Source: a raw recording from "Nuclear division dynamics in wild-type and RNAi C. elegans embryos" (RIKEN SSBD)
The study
A collection of 3D time-lapse recordings of early C. elegans embryos, either wild type or with one gene silenced by RNAi, made to measure nuclear division dynamics.

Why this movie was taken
It is one of several wild-type (N2) recordings in the collection, with no gene silenced; it was not chosen for any particular event. Imaging is label-free DIC, so there are no fluorescent markers and grey levels reflect optical relief, not the amount of any molecule. The six panels are six focal planes of the same embryo, 3.5 µm apart, in reading order (top row left to right, then bottom row); they are not six embryos or six times, and a nucleus can pass from one panel to the next. Material between or outside these planes may be missed. Scale 0.158 µm per pixel. There are 180 frames, 40 s apart, from 0 to 119.3 min; time since fertilisation is not recorded, and anterior is not marked. Each frame was shrunk and divided by its median brightness, so overall brightness changes cannot be interpreted. Seventeen frames are missing and appear black; these are gaps in the copy, not events.

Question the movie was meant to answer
In an embryo with no gene silenced, when and where do nuclei divide, and how do their positions and shapes change over time?

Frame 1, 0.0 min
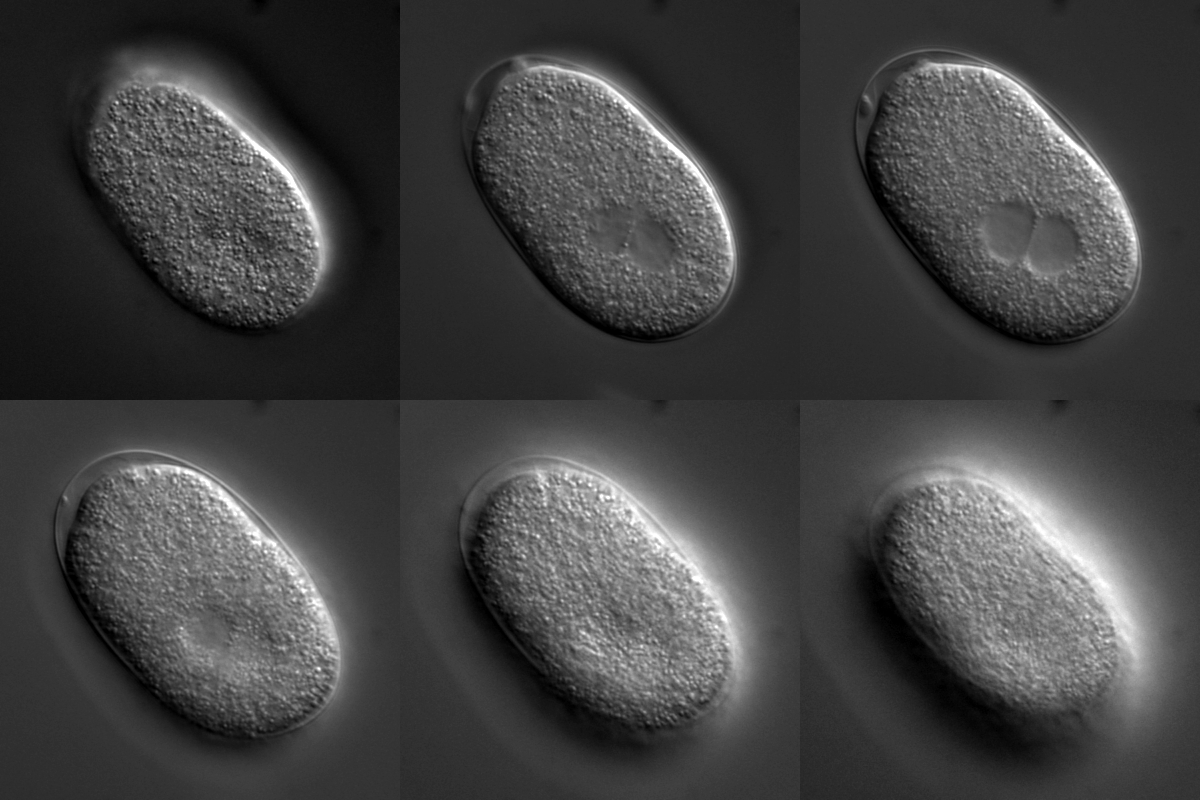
The system is a *C. elegans* zygote, a single large cell inside a stiff eggshell. Yolk granules and other organelles roughen its cytoplasm in DIC, while nuclei exclude them and appear smooth. From other work, the sperm brings in the centrosomes and sets the posterior pole, PAR proteins polarise the cortex, and the maternal pronucleus travels on microtubules to meet the paternal one. The joined pair is then centred and rotated by dynein-dependent forces so that the first spindle lies along the long axis, and unequal cortical pulling makes a larger AB and a smaller P1. With no gene silenced, this recording gives the normal timing and geometry of those divisions, against which RNAi embryos can be compared.

The zygote has just completed pronuclear meeting and has not entered mitosis. Two similarly large, round pronuclei press together along a flat interface, sharpest in the third plane, with both envelopes apparently intact and no cleavage furrow. They lie off-centre, toward one end, which is probably posterior because meeting normally occurs there. A small body in the gap under the shell at the opposite end, probably a polar body, supports that reading. Centration therefore still lies ahead; the centrosomes cannot be resolved here.

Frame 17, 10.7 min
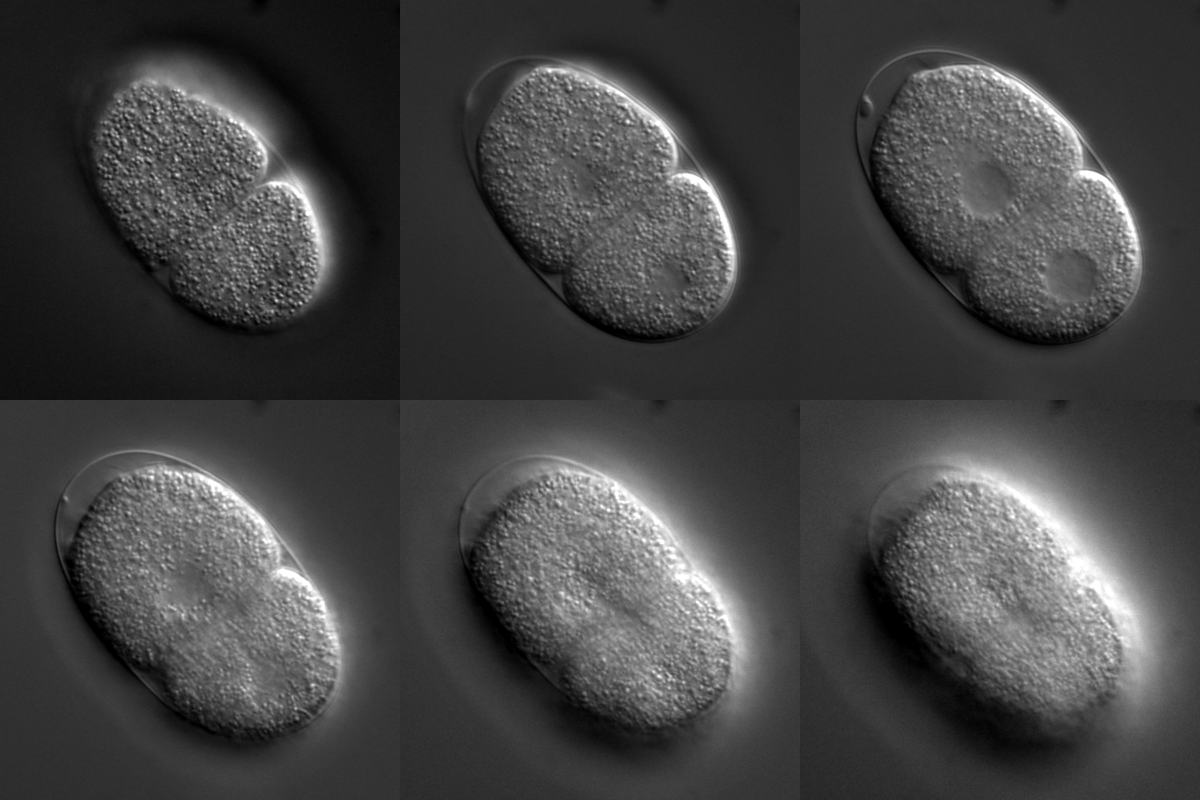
The zygote has completed its first mitosis and unequal cytokinesis, making a larger cell, AB, and a smaller one, P1. P1 formed at the end where the pronuclei met, which supports calling that end posterior. The nuclear complex was already central and rounded into one outline by 1.3 min, and that smooth outline was lost by 3.3 min, marking nuclear envelope breakdown. By 4.7 min a granule-free bar lay along the long axis in the third plane, the expected footprint of the first spindle. By 5.3 min a shallow indentation had begun on one flank, and by 7.3 min furrows on both flanks were joined by a boundary, so ingression was fast once started.

Centration fits dynein pulling on microtubules, and the lengthwise spindle zone shows that the pair had also been turned onto the long axis. The off-centre cut probably reflects stronger posterior cortical pulling (GPR-1/2, LIN-5 and dynein in other work), which shifts the spindle and hence the actomyosin furrow; the forces themselves are not resolved here.

Both daughters now have round, granule-free nuclei in the third plane, so envelopes have re-formed and the nuclei have swollen by import: they are in interphase. The AB nucleus lies fairly centrally, while P1's remains toward the posterior pole.

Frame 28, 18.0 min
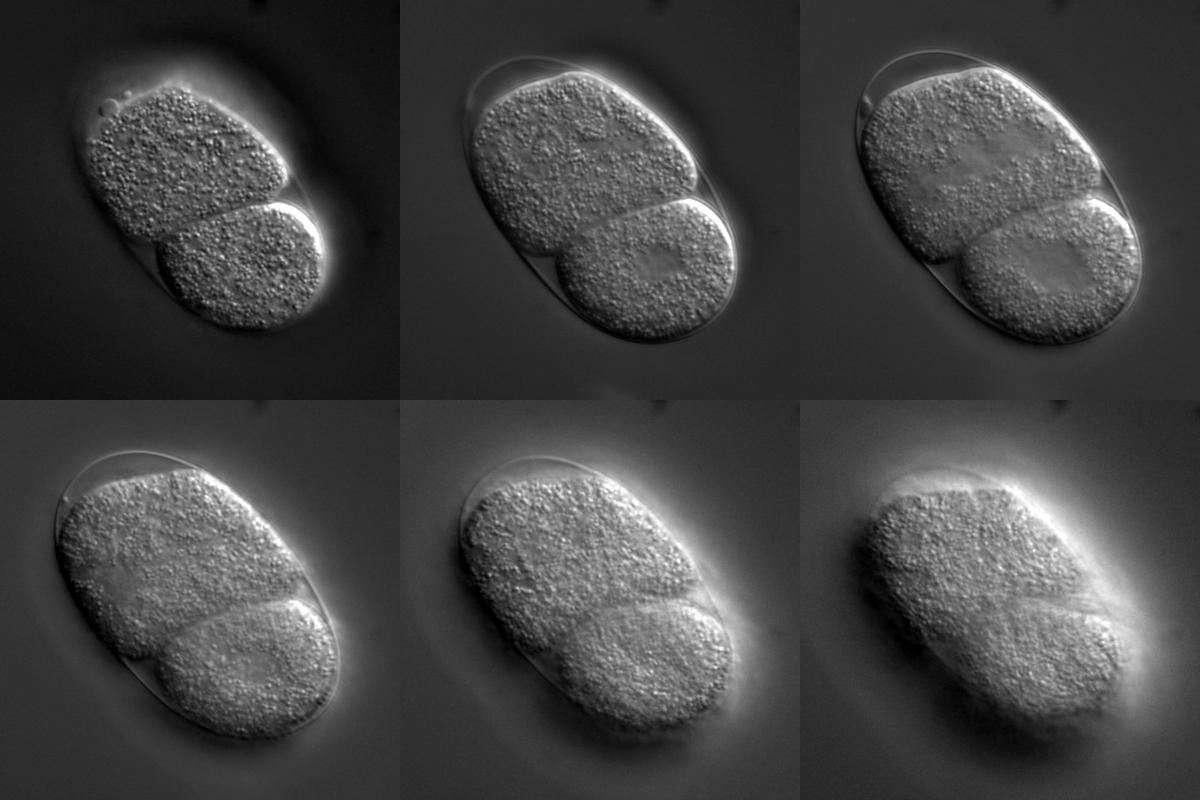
AB has entered its second mitosis ahead of P1 and is now probably in anaphase. AB's nucleus enlarged and stayed round until 15.3 min, when granules around it lay in radial rows, consistent with growing microtubule asters. By 16.0 min only an irregular clear patch remained, indicating nuclear envelope breakdown, while P1's nucleus stayed round until 17.3 min. P1's clear area is now elongated and ragged, so its envelope is probably breaking down, about 2 min after AB's. In other work, larger size and an excess of mitotic regulators such as PLK-1 and CDC-25 speed AB, while the replication checkpoint slows P1 [PMC7972452].

P1's nucleus has moved from near the posterior pole toward the cell centre, consistent with microtubule-based centration; its centrosomal rotation cannot be resolved.

AB's granule-free zone now stretches across the embryo, marking a roughly transverse spindle. AB has broadened and flattened anteriorly, and the AB–P1 boundary, still upright at 17.3 min, has begun to tilt. This is an early step toward placing ABa and ABp. The elongating cell has little room across the rigid shell, but in other work the tilt depends on chiral counter-rotating actomyosin flow rather than on spindle elongation [PMC7394549]; neither flow nor force is seen here. No AB furrow is evident yet.

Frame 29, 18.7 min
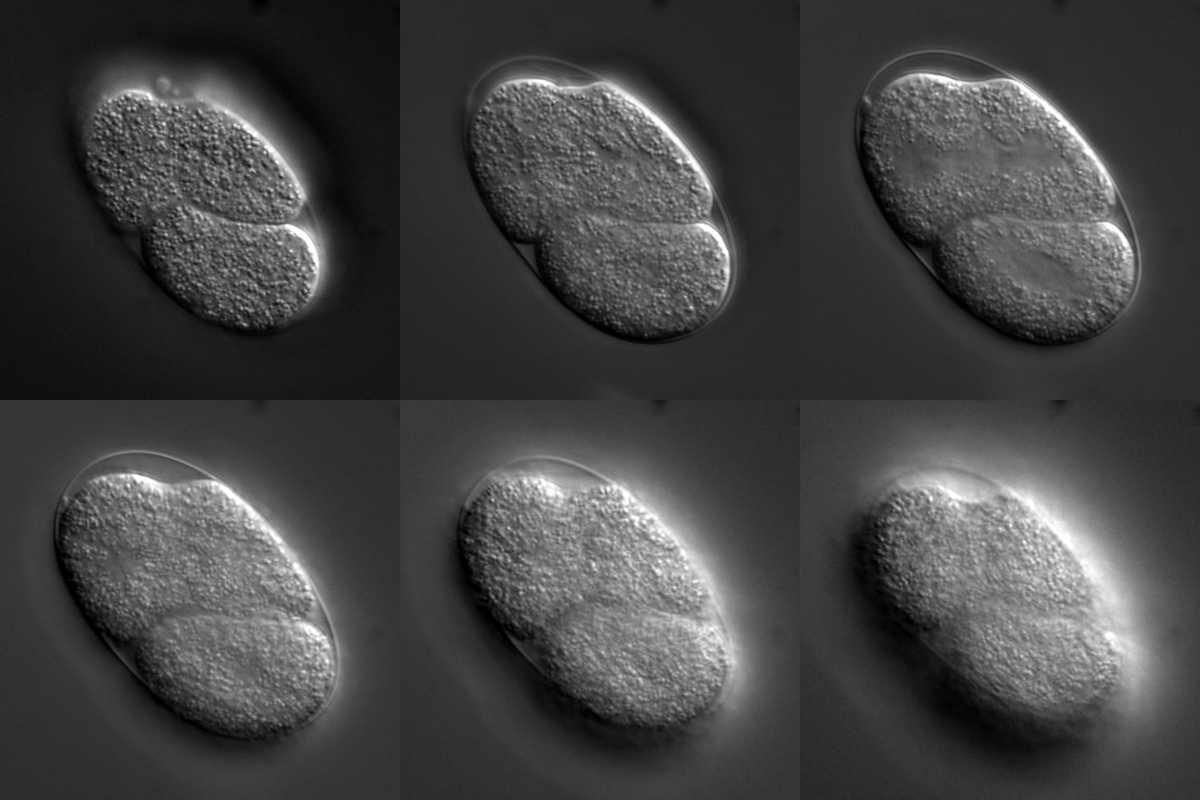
AB has begun cytokinesis. A notch now indents its free anterior surface in the second to sixth planes, where that surface was smooth 40 s earlier, while no matching furrow is clear on the side touching P1. An actomyosin ring is probably tightening from the free side first, placed by midzone and astral signals. In the first plane, small bodies attached to AB, probably polar-body material, have moved to near the notch, consistent with surface flow toward the furrow or with AB's rotation.

AB's granule-free spindle zone is longer and has swung toward the embryo's long axis, and the AB–P1 boundary has swung with it, so spindle and cell are turning together. One flank of AB now reaches farther posteriorly: the posterior half should become ABp and the other ABa. In other work, this skew is driven by the two halves of the AB cortex counter-rotating against surfaces of unequal friction [PMC7394549], and ABp's side becomes dorsal.

P1's nuclear outline has given way to a narrow clear zone lying lengthwise but obliquely, consistent with envelope breakdown and a spindle assembling close to the anterior–posterior axis.

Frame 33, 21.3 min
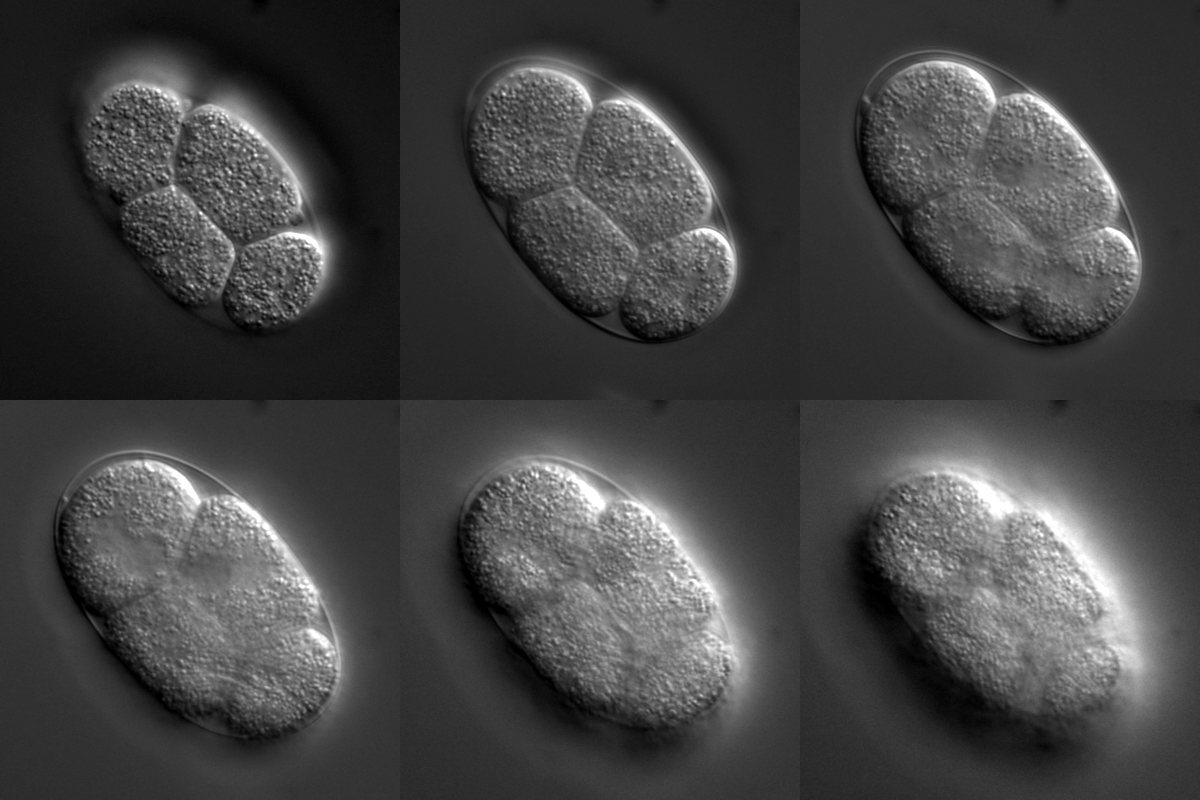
The embryo has reached the four-cell arrangement, although P1's cytokinesis is not visibly complete at every depth. By 19.3 min AB's notch had deepened into a cleft, and in the first plane a boundary reached P1 while deeper planes were still only indented. This supports one-sided ring closure. P1 had no furrow then, but by 20.7 min a larger EMS and smaller P2 were separated in the first plane, consistent with P1's lag. In the third plane EMS and P2 are still divided by only a partial furrow from the outer flank, with clear spindle material on both sides.

ABp now lies along one flank and EMS along the other, meeting in a long contact that keeps ABa from P2. AB's skew, followed by packing within the shell, probably produced this rhombus, making ABp's side dorsal and EMS's ventral. P2 touches both ABp and EMS; in other work, it signals to them through Notch and Wnt respectively. Smooth areas in ABa and ABp are probably re-forming nuclei.

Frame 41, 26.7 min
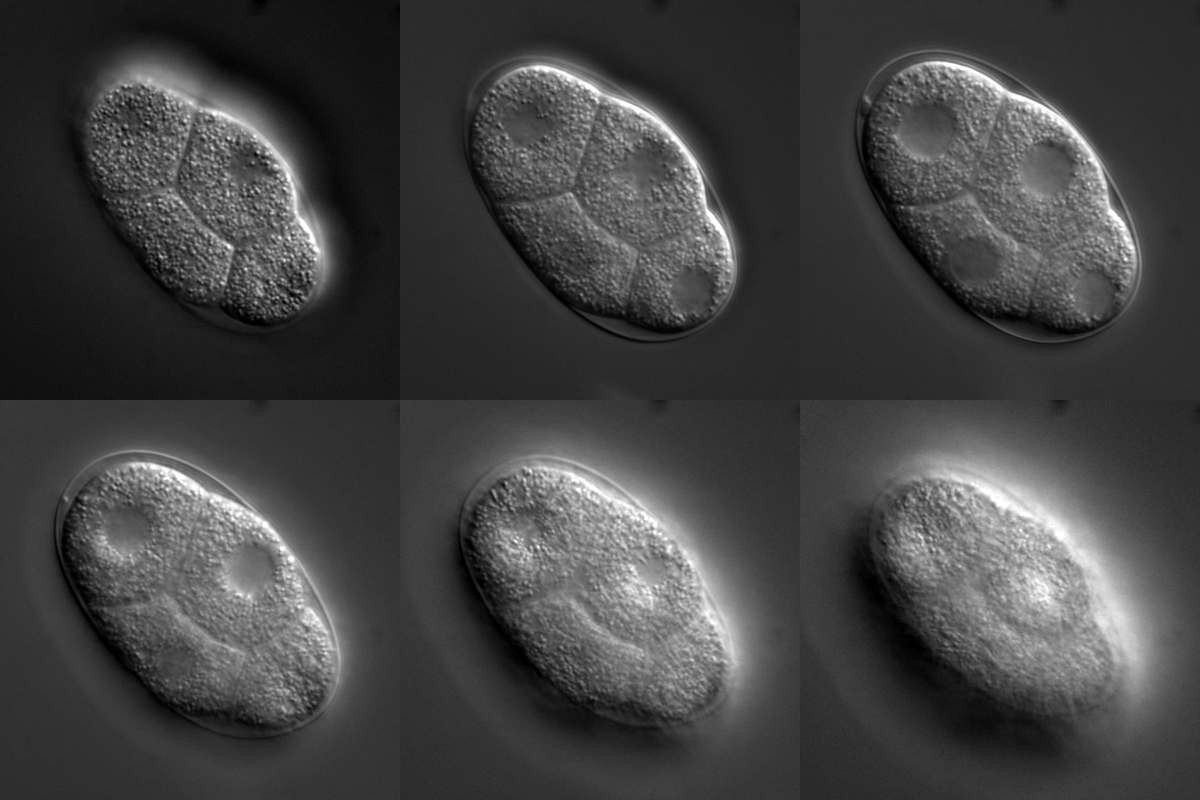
All four cells have left mitosis and are now in interphase, so this is a settled four-cell embryo. A boundary crossed the remaining EMS–P2 bridge in the third plane by 22.0 min, completing P1's cleavage there. By 24.0 min every cell had a round, granule-free nucleus, confirming that the earlier smooth areas were re-forming nuclei. They have since enlarged, probably through nuclear import and chromatin decondensation. None has visibly broken down, and the ABa and ABp nuclei look larger than P2's, in keeping with cell size.

The ABa nucleus has shifted from the fourth and fifth planes into the second to fourth, more than growth alone readily explains, so microtubule forces are probably recentring it. EMS's nucleus has moved about 4 µm toward that cell's ventral surface, while P2's has stayed close to the posterior cortex; if microtubules position both, they do so differently in the two sisters.

The cells have also compacted: rounded flanks and deep clefts gave way to broader, straighter contacts, with P2 flattening last, between 24.7 and 26.0 min. Loss of mitotic cortical tension plus cadherin adhesion probably drives this, enlarging the contacts through which P2 can signal.

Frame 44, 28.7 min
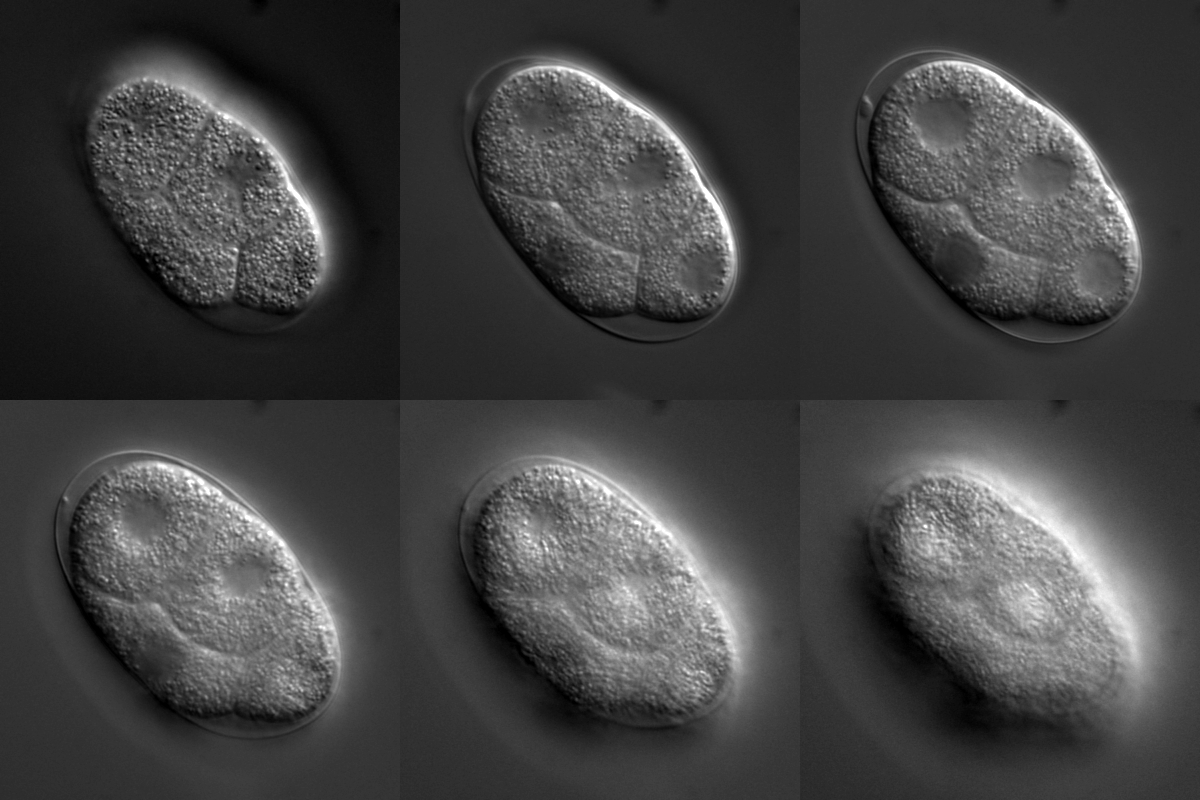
The four cells are repacking while all four nuclei remain discrete, so no third-round mitosis is evident yet. The ABp–P2 outline has smoothed dorsally, while a notch has opened ventrally between EMS and P2, most clearly by 28.0 min, and EMS's dorsal-posterior corner has sharpened into a wedge between ABp and P2. Changing cortical tension and adhesion could redistribute these contacts. A slight roll of the cells inside the shell may contribute: since 26.7 min the ABa and P2 nuclei have shifted about 2–3 µm dorsally while EMS's has moved about 2 µm ventrally.

The ABa–ABp boundary has faded from the second and third planes. The membrane has probably tilted, losing DIC relief, because the two nuclei stay separate and fusion would be abnormal here. ABp's nucleus has become clearer in the second plane and weaker in the fourth, while ABa's has faded in the second, which fits a tilt of the pair.

ABp's nucleus has also changed from round to slightly oval in the third plane. Centrosomal microtubules pressing or pulling on it in prophase could cause this, but neither centrosomes nor chromosome condensation is resolved.

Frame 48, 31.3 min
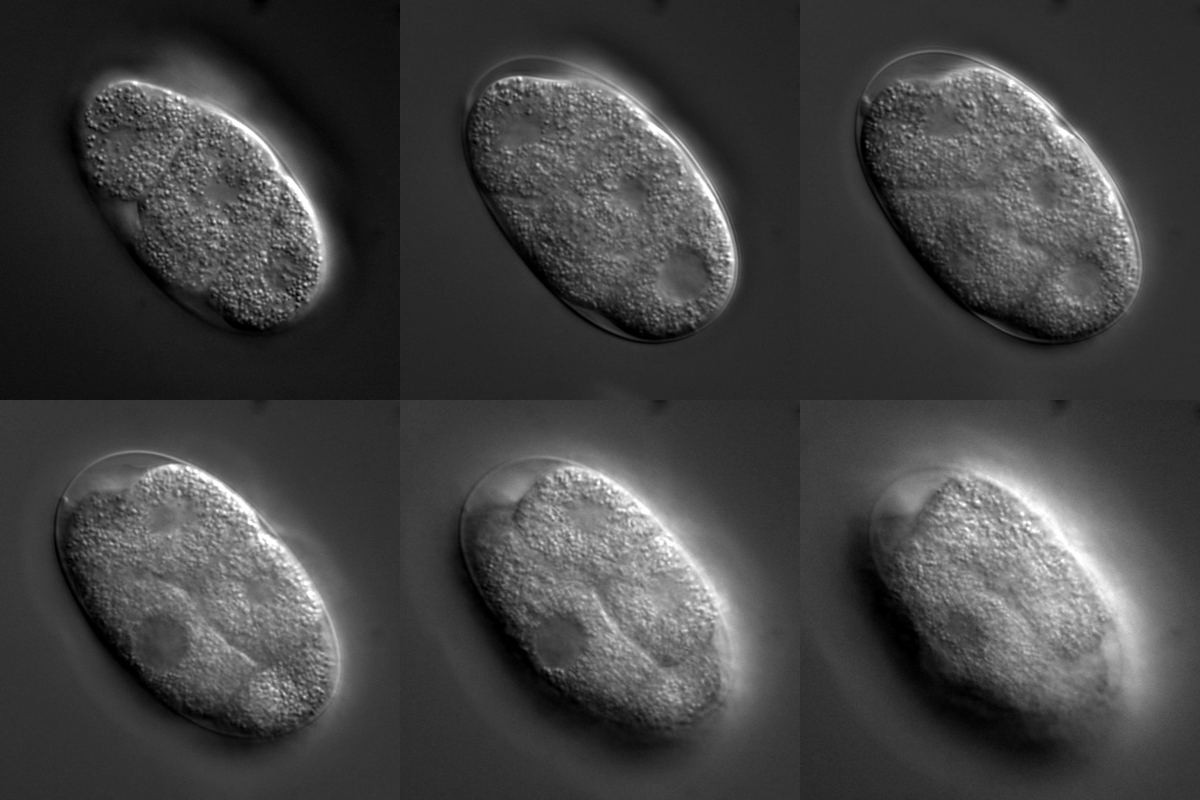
ABa and ABp have entered the third round of mitosis together and are probably in anaphase, while EMS and P2 still lag with discrete, round nuclei. Both AB nuclei were still round at 29.3 min, had shrunk by 30.0 min and were vague clear patches by 30.7 min, marking envelope breakdown, which supports the earlier prophase reading. Clear patches in each cell now recur in shallow and deep planes, consistent with spindles running obliquely through the depth of the embryo, across the future left–right axis.

The cells then rolled within the shell in 40 s. EMS's nucleus dropped from the second to fourth planes into the fourth to sixth, and EMS disappeared from the first plane, where ABa and ABp now meet. The shell outline stayed in place, so this is not refocusing. The cause is not visible. The two AB spindles elongating against the confining shell could push the cells round; chiral cortical flow is an alternative, since in other work ABa and ABp skew about 20° in this division through counter-rotating actomyosin flow [PMC4269833].

ABa's mass shifts from one flank to the other with depth, leaving a deep anterior gap, possibly an early left–right skew. Completed AB cleavage is not resolved.

